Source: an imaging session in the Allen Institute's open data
# A shared signal in motor cortex lasts as long as a drink, while the neuron in charge of the water does almost nothing

In this session one neuron in a mouse's motor cortex was put in control of a water spout. The mouse collected water on all 19 trials, yet the neuron gave no sign of working for it. Its resting brightness had drifted upward, and that alone carried the spout to the mouth. What was meant as a lesson in controlling one cell became a short run of free drinks at irregular times.

The surrounding cortex did respond to those drinks. A weak signal shared across most of the sampled tissue rose as licking began, sagged briefly a second after the water, and then stayed up until licking stopped. The one vigorously active neuron fell nearly silent while the spout approached and did little during steady drinking. It fired near the start and end of a drink, and most strongly at stray touches of the spout. These signals lay beneath much larger changes that look like coordinated firing but are almost certainly movements of the image.

## The circuit and the experiment

The recording comes from 150 micrometres below the surface of primary motor cortex, in upper layer 2/3, in a five-month-old, water-restricted female mouse. Excitatory neurons in this layer combine input from sensory cortex and thalamus, excite one another, and drive the deeper cells that send commands to the brainstem and spinal cord. Here they were genetically targeted to make jGCaMP8s, a fast, sensitive protein that brightens when spikes let calcium into a cell (Zhang and colleagues, Nature, 2023). A burst of spikes appears as a transient: a quick rise in brightness and a slower decay.

In the task, the brightness of one chosen cell, the conditioned neuron, sets the speed of a motorised spout. The spout withdraws, a tone sounds about three quarters of a second later, and brightness above a threshold then drives the spout back over 7 mm. A lick releases the water, and the spout stays within reach until the next trial. Other work shows that mice learn this within minutes. The conditioned neuron roughly doubles its response by the fortieth trial and moves the spout in brief bursts, while most of its neighbours change little (Daie and colleagues, bioRxiv preprint, 2026).

This session had 104 seconds of rest and, five minutes later, 11.4 minutes of task, imaged at 58 frames per second. The mouse's previous training is not recorded. Brightness was followed at 29 sites monitored during the experiment, including the conditioned neuron, and in a separate set of 116 patches outlined automatically afterwards. Many of these may not be cell bodies. All of them also collect light from the neuropil, the mesh of axons and dendrites between cells. Tissue movement is inferred from these brightness records, without images or video.

The mouse drank in a stereotyped way. Once the spout had been slowed, after the third trial, her tongue first met it about 1 mm short of its final position and 0.45 seconds before the water. She then licked for another 2.7 to 4.6 seconds. On every trial the rhythm slowed as the bout went on, on average from 8.3 to 6.9 licks per second.

## A shared signal sags once, then holds until licking stops

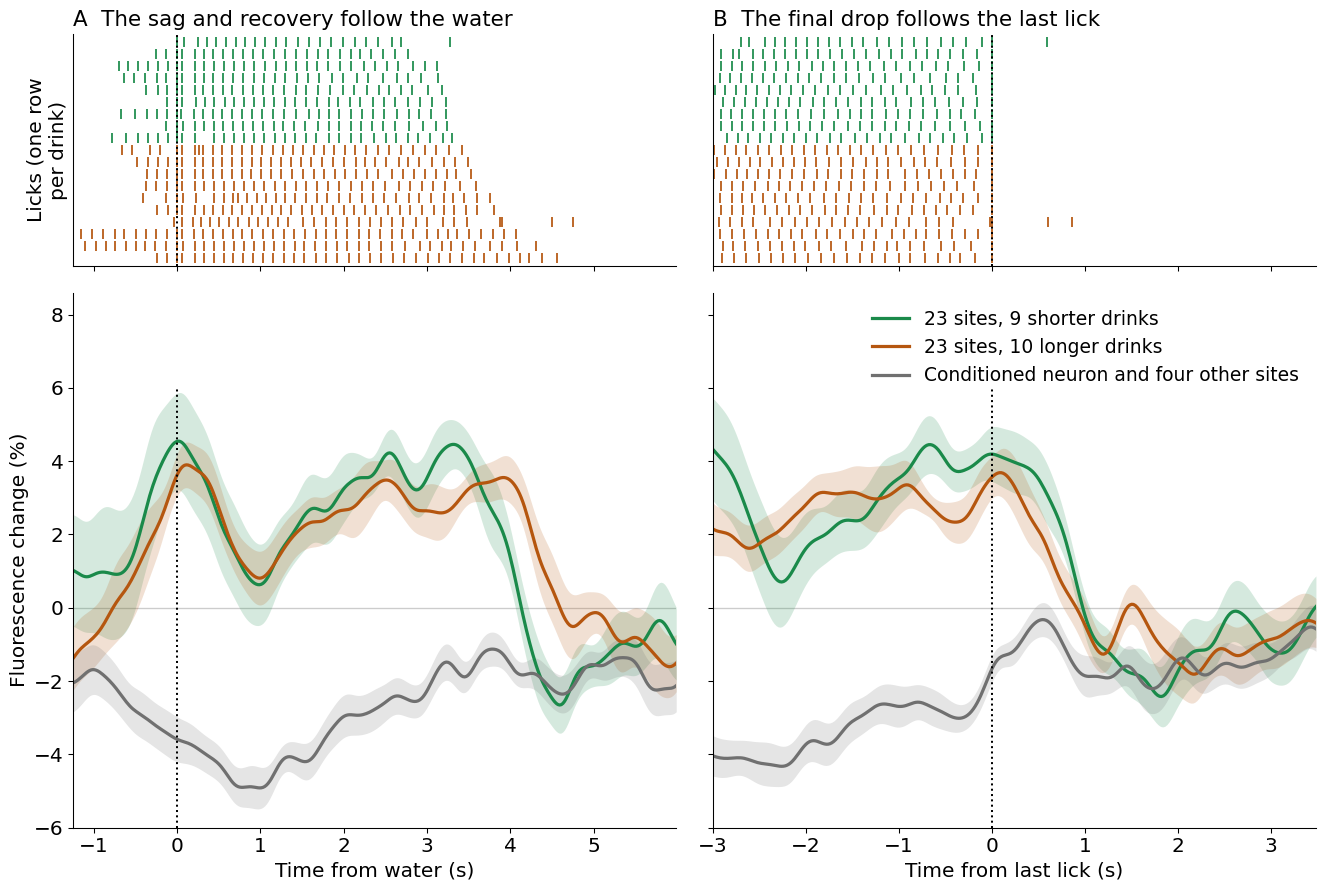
Twenty-three of the 29 sites rose and fell together (green and brown; shading in the figures is the standard error). With image movement discounted, their common signal stood 3.8% above its between-trial level when water arrived. One second later it had sagged to 1.1%, although the mouse was licking at full speed. The sag occurred on all 19 trials. The signal then recovered on 17 of the 19, and stood at 3.5% in the final second of licking.

This recovery did not anticipate the end of the drink. It was half complete about 1.5 seconds after the water in short and long bouts alike (panel A). Roughly a second before the typical bout ended the signal had already reached 3.5%, and it climbed no further.

When licking stopped, the signal dropped by 4.6 percentage points and ended slightly below its usual level (panel B). It fell on every trial and at all 23 sites, and was halfway down 0.8 seconds after the last lick. Longer bouts had later drops (rank correlation 0.63).

Movement of the image is a poor explanation for the final drop. The drop was about the same size, 4.8 points, with no allowance for movement. Among the 23, it had the same sign at sites that image shifts brighten and at sites that they dim. It also appeared, more weakly, in the neuropil around the 116 patches, which fell by 1.4% on average and did so on 17 of 19 trials. The first peak is less secure, because the tissue was jolting as licking began.

The signal was not universal. The conditioned neuron and four other sites dimmed by about 4% early in drinking (grey). Between trials they were also only loosely tied to the majority, with a typical correlation of 0.19, compared with 0.44 within the majority. They might belong to a differently driven group of cells, or lie where blood vessels or a slow shift of the tissue reduce the light.

Nor was the signal specific to drinking. It rose by about 3 points when the mouse touched the dry spout between trials (8 of 9 occasions), and by 3.6 points when the spout withdrew (16 of 18), although withdrawal usually brought a jolt too.

A small signal spread so widely is probably the summed activity of many axons and dendrites. The rhythm of licking is known to be generated in the brainstem, so cortex need not command each lick. A plausible reading is that input to this layer rises whenever the mouse moves or is roused, and stays up while she drinks. The sag could be a lull once the tongue has found the water, but it need not be neural. All 29 sites brightened as it passed, the five dimmed ones about as much as the rest. That would also fit a brief widening of blood vessels, which absorb light and can change fluorescence as much as average neural responses do (Yogesh and colleagues, eLife, 2025).

## One neuron pauses for the approach and fires around the edges of a drink

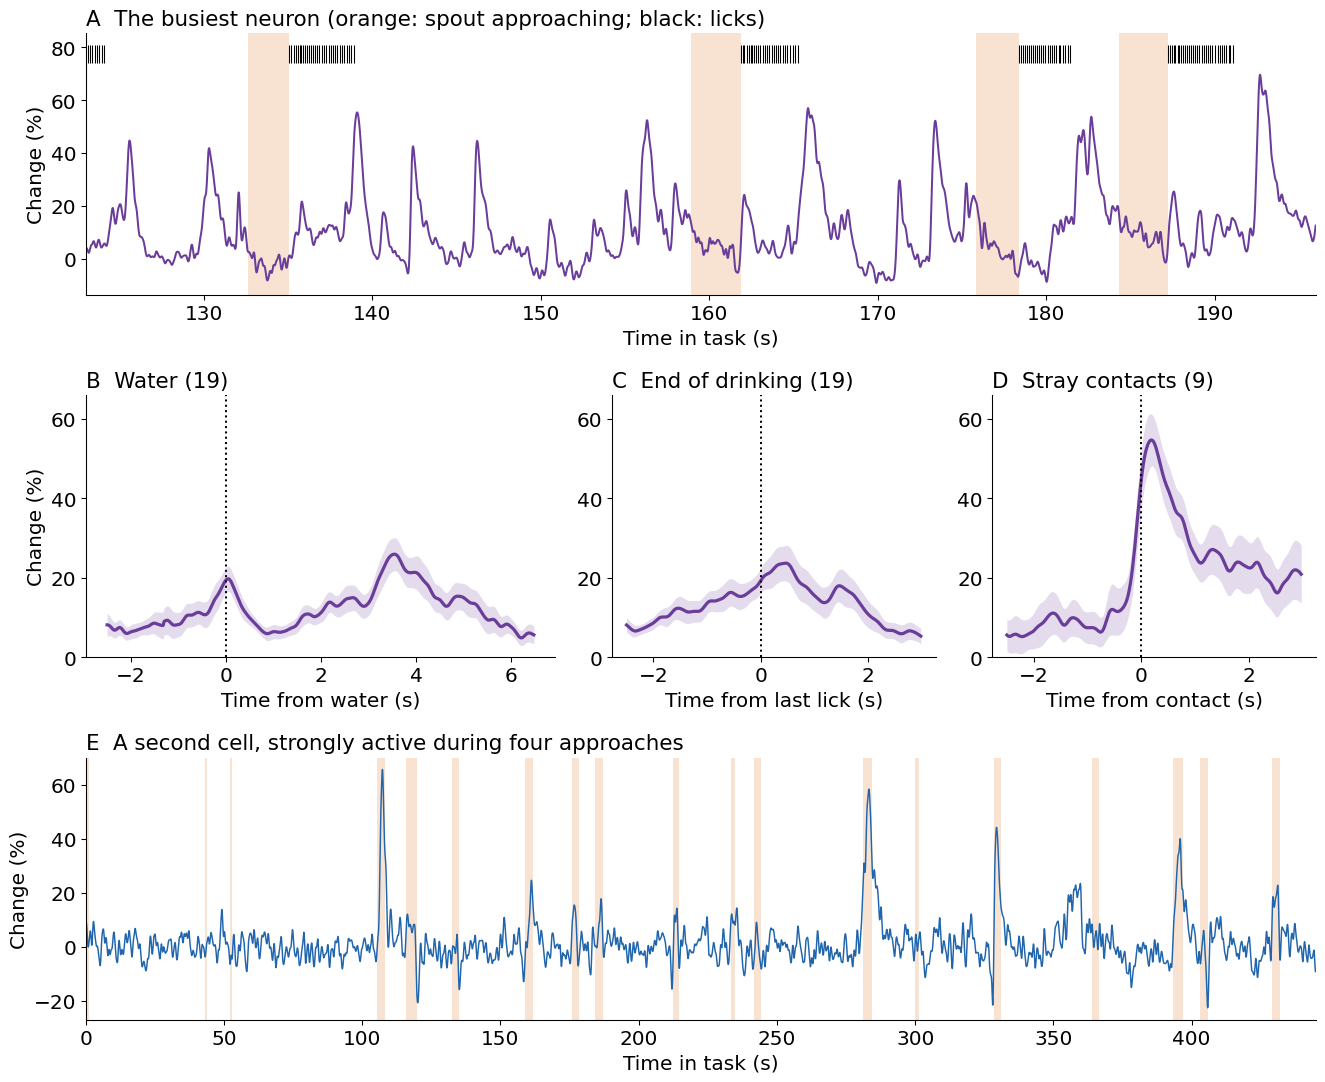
One site held an unmistakably active neuron. It produced 193 transients, about 17 per minute, which typically peaked 39% above baseline and decayed by half in about 0.4 seconds. Panel A shows a stretch in which its pattern is especially clear.

Between the tone and the first lick, this neuron almost stopped. In 45 seconds of spout approach it produced one transient, where its overall rate predicts 13 (p < 0.001 against time-shifted activity). As the tongue met the spout it briefly produced transients at twice its usual rate, and then subsided. During early, steady drinking it averaged 7% above baseline, no more than the 9% it averaged between trials.

Around the last lick, its average rose to 18%, exceeding the early drinking level on 16 of 19 trials. It produced 15 transients in that period where 8 were expected (p = 0.006). The preference held in both odd and even trials, and survived discounting both image movement and the shared signal. The timing was loose, however. The rise lined up just as well with a fixed delay of about 3.5 seconds from the water (panel B) as with the last lick (panel C), so stopping may not be what drives it.

Its largest average response came outside the trials altogether. On nine occasions the mouse touched the spout after a pause, with no water on offer. Around these stray contacts the neuron averaged 39% above baseline, against 11% at comparable moments nearby, and its mean response peaked above 50% (panel D). The rise was already under way at the moment of contact. A stray touch thus came with far more activity than a run of rewarded licks.

Water itself does not seem to matter much to this cell. It kept the same rate, 16.5 transients per minute, through the last four minutes, when no water came. Two thirds of all its transients occurred more than two seconds from any spout contact, close to the share of time spent that way. The best guess is that it takes part in some occasional movement of the mouth, face or forelimb, which the mouse withholds while waiting for the spout and resumes after drinking. Grooming would fit, since the contact sensor may register a paw as well as a tongue. The pause could come from local inhibition or from loss of the input that drives that movement.

## A second cell fills the pause, but only occasionally

Another cell was active mainly in the period when the first was silent (panel E). On four of the 19 approaches it brightened by 40 to 66%, peaking 0.8 to 2.6 seconds after the tone and always before the first lick. On the twelve other slow approaches it averaged only 5% above baseline. The signal was its own. Over the four large responses its surrounding neuropil rose by 2% or less, and the cell was barely affected by the image shifts that dominated other patches.

All four large responses followed long waits, of 26 to 52 seconds since the previous water, against a median wait of 21 seconds. Across trials, its response grew with the wait (rank correlation 0.59). This might reflect an input that adapts and recovers over tens of seconds, or an orienting response that is stronger when the mouse has disengaged. The evidence is thin: two other long waits produced almost nothing, and this cell was singled out from more than a hundred.

Together, the two cells suggest an order within a trial, with one active during the approach and the other at first contact and after the drink. They cannot establish a population sequence, because few other cells were visibly active. Outside periods of tissue movement, only three or four of the 29 sites and fewer than ten of the 116 patches showed clearly more upward than downward events. Transients smaller than about 8% at the sites, or 15% in the patches, would have been missed. The scarcity may therefore reflect poor visibility as much as sparse firing.

## The conditioned neuron won every trial without bursting

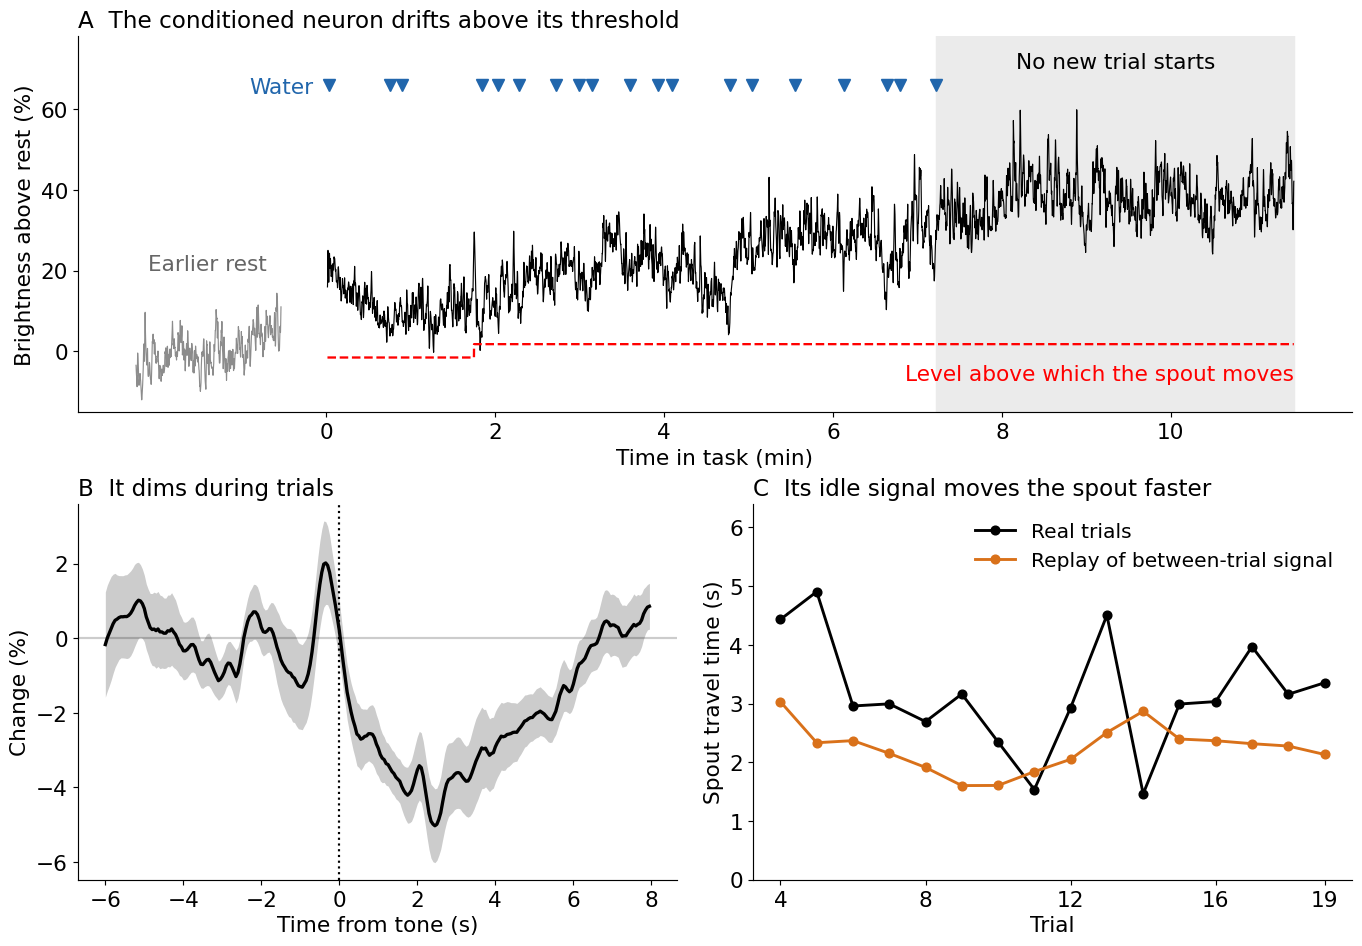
The threshold for moving the spout was set close to the conditioned neuron's brightness at rest. In the first minute of the task the cell was already 12% brighter than that resting level, and in the last four minutes it was 37% brighter. Over the seven minutes in which trials ran, it was above threshold about 96% of the time. The first three trials ended in about a second. The spout was then made five times less sensitive, and later less sensitive again, but it still arrived every time.

The neuron's own activity contributed little. It showed nine small transients of about 10% in undisturbed parts of the recording, and nothing comparable during any trial. In fact it dimmed during trials, by 4% on average and on 17 of the 19 (panel B). Image movement explains a third or more of that dimming. The remainder need not be inhibition, since four other sites dimmed in a similar way.

The clearest test is to ask what its brightness between trials would have done to the spout. From the fourth trial onward, every such stretch would have earned water. Stretches near each trial would have delivered the spout in a median of 2.3 seconds, whereas real trials took 3.0 seconds. The real trial was slower in 14 of 16 cases (panel C). Part of that gap may be built in, because trials tended to begin when the signal was slightly low, but there is no hint of an added push from the cell. Its brightness during the earlier rest would always have succeeded at the first sensitivity, but only about 16% of the time at the intermediate one, and never at the last.

The upward drift was not special to this neuron. It gained 23% from the first minute of the task to the last, while the median site gained 17% and the median patch 24%, and some of each dimmed. A slow change in focus or optical conditions is the likely cause.

The drift eventually appears to have locked the task. A new trial required the control signal to stay low for a fifth of a second, and the neuron never stayed below threshold that long. Instead, trials began when the equipment briefly froze on a low reading, which explains their irregular timing. After the nineteenth reward the cell was so bright that such readings all but vanished, and no trial began in the remaining 254 seconds.

Learning in this task is thought to depend on reward following some patterns of activity and not others, so that the connections producing the useful patterns are strengthened. Here water came whatever the neuron did. The session shows no learned control, but it gave the circuit almost no reason to learn, and only 19 trials in which to do so.

## Two apparent ensembles are shifts of the image

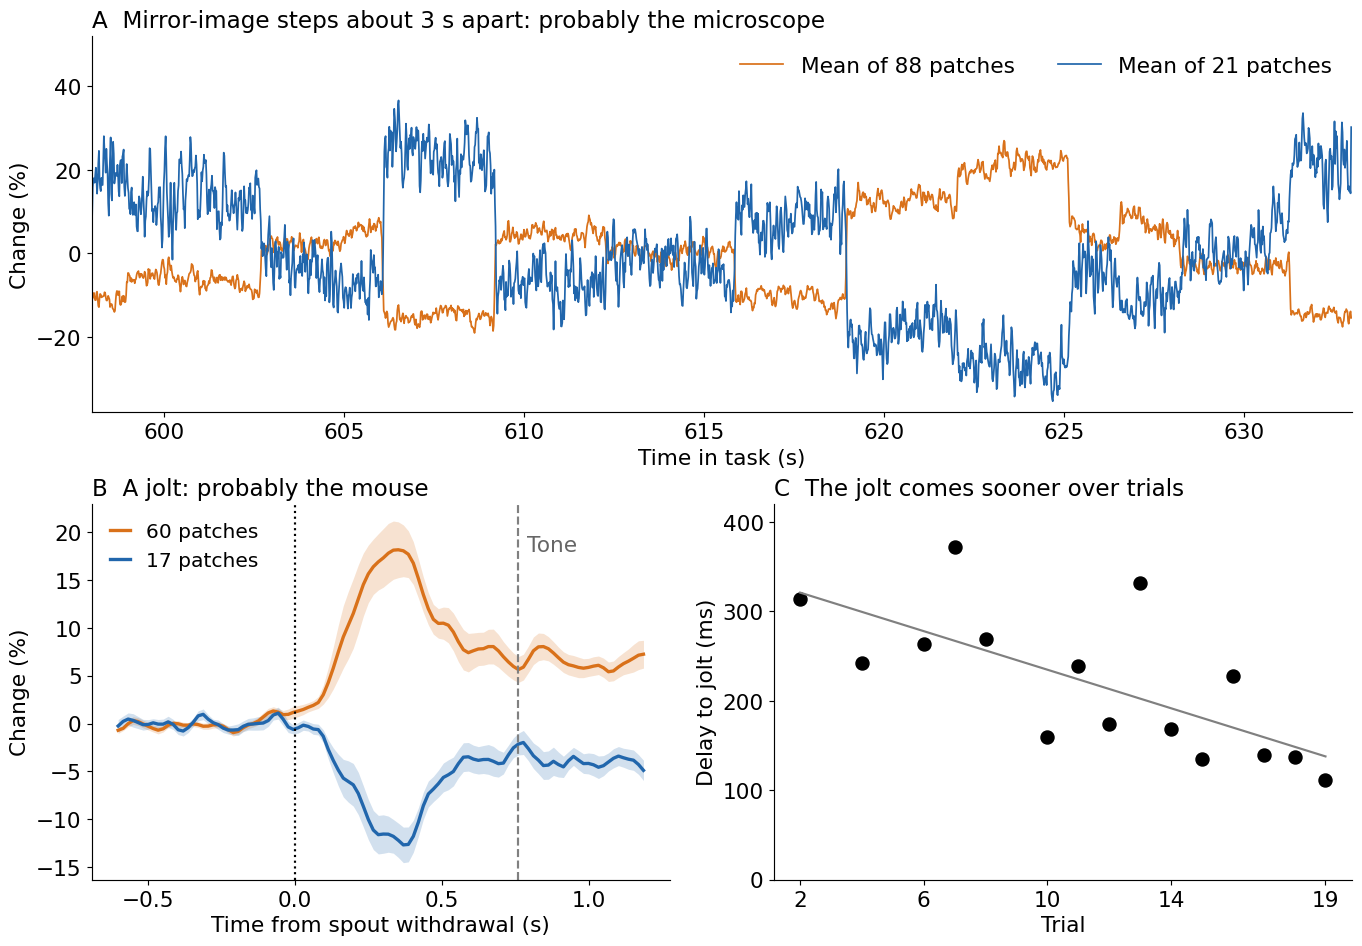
At first sight the tissue seems to contain two opposed groups of cells. When 88 of the patches brightened, typically by 9%, another 21 dimmed, typically by 13%, and the reverse. There were 99 clear switches of this kind during the task and 13 during rest. They resemble two assemblies that inhibit each other.

Their timing rules that out. The switches were complete within two frames, or 34 milliseconds, and were as fast downward as upward. The real neuron described above needed ten times as long to lose half its signal. The switches also kept to a clock: 95 of the 98 intervals were longer than three seconds, and 26 fell between 3.0 and 3.15 seconds. The probable source is the microscope's automatic position correction, moving some structures into focus and others out. Shifts of a few micrometres in depth are known to produce false activity in small structures (Ryan and colleagues, Journal of Physiology, 2020).

These steps and faster movements together accounted for about 80% of a typical patch's fluctuation, leaving slow drift aside. Without them, the typical strength of correlation between two patches fell from 0.57 to 0.05. The patches thus offer no evidence of tightly coupled assemblies, although real activity that happened to share the pattern of the movements would be hidden.

## The mouse seems to react to the departing spout, and to get quicker

A second kind of movement was tied to behaviour. About a third of a second after the spout began to withdraw, and well before the tone, 60 patches brightened and 17 dimmed with mirror-image time courses (panel B). This could pass for anticipatory activity in two thirds of the population, but in all except five patches it was just one shared push-and-pull pattern, as expected if the tissue moved.

Nearly the same pattern across patches appeared at the first lick (correlation 0.94), and in brief twitches late in the session when the spout was stationary (0.87). The likely cause is the brain shifting as the mouse braces or reaches. Such jolts filled 61% of the time from just before the first lick until the water. They filled less than 1% of the time between trials, and were absent during steady drinking.

The jolts give an indirect measure of reaction time. One followed 15 of the 18 withdrawals, and the delay to half its height shrank from about 270 milliseconds for the first five to about 140 for the last five (panel C; rank correlation with trial number −0.76, p = 0.001). The spout's own start varied by only 10 milliseconds, and the imaging and behaviour clocks stayed within about 15 milliseconds of each other. A passive knock from the motor should neither skip trials nor speed up in this way.

Withdrawal was the earliest sign that water was coming, after waits that ranged from 6 to 52 seconds. The mouse may have been learning, or relearning, to treat it as the cue. Rising alertness would produce the same trend, and one session cannot separate the two. Either way, the animal appears to have responded more quickly to the spout over these seven minutes, with no matching gain in the neuron that was supposed to move it.

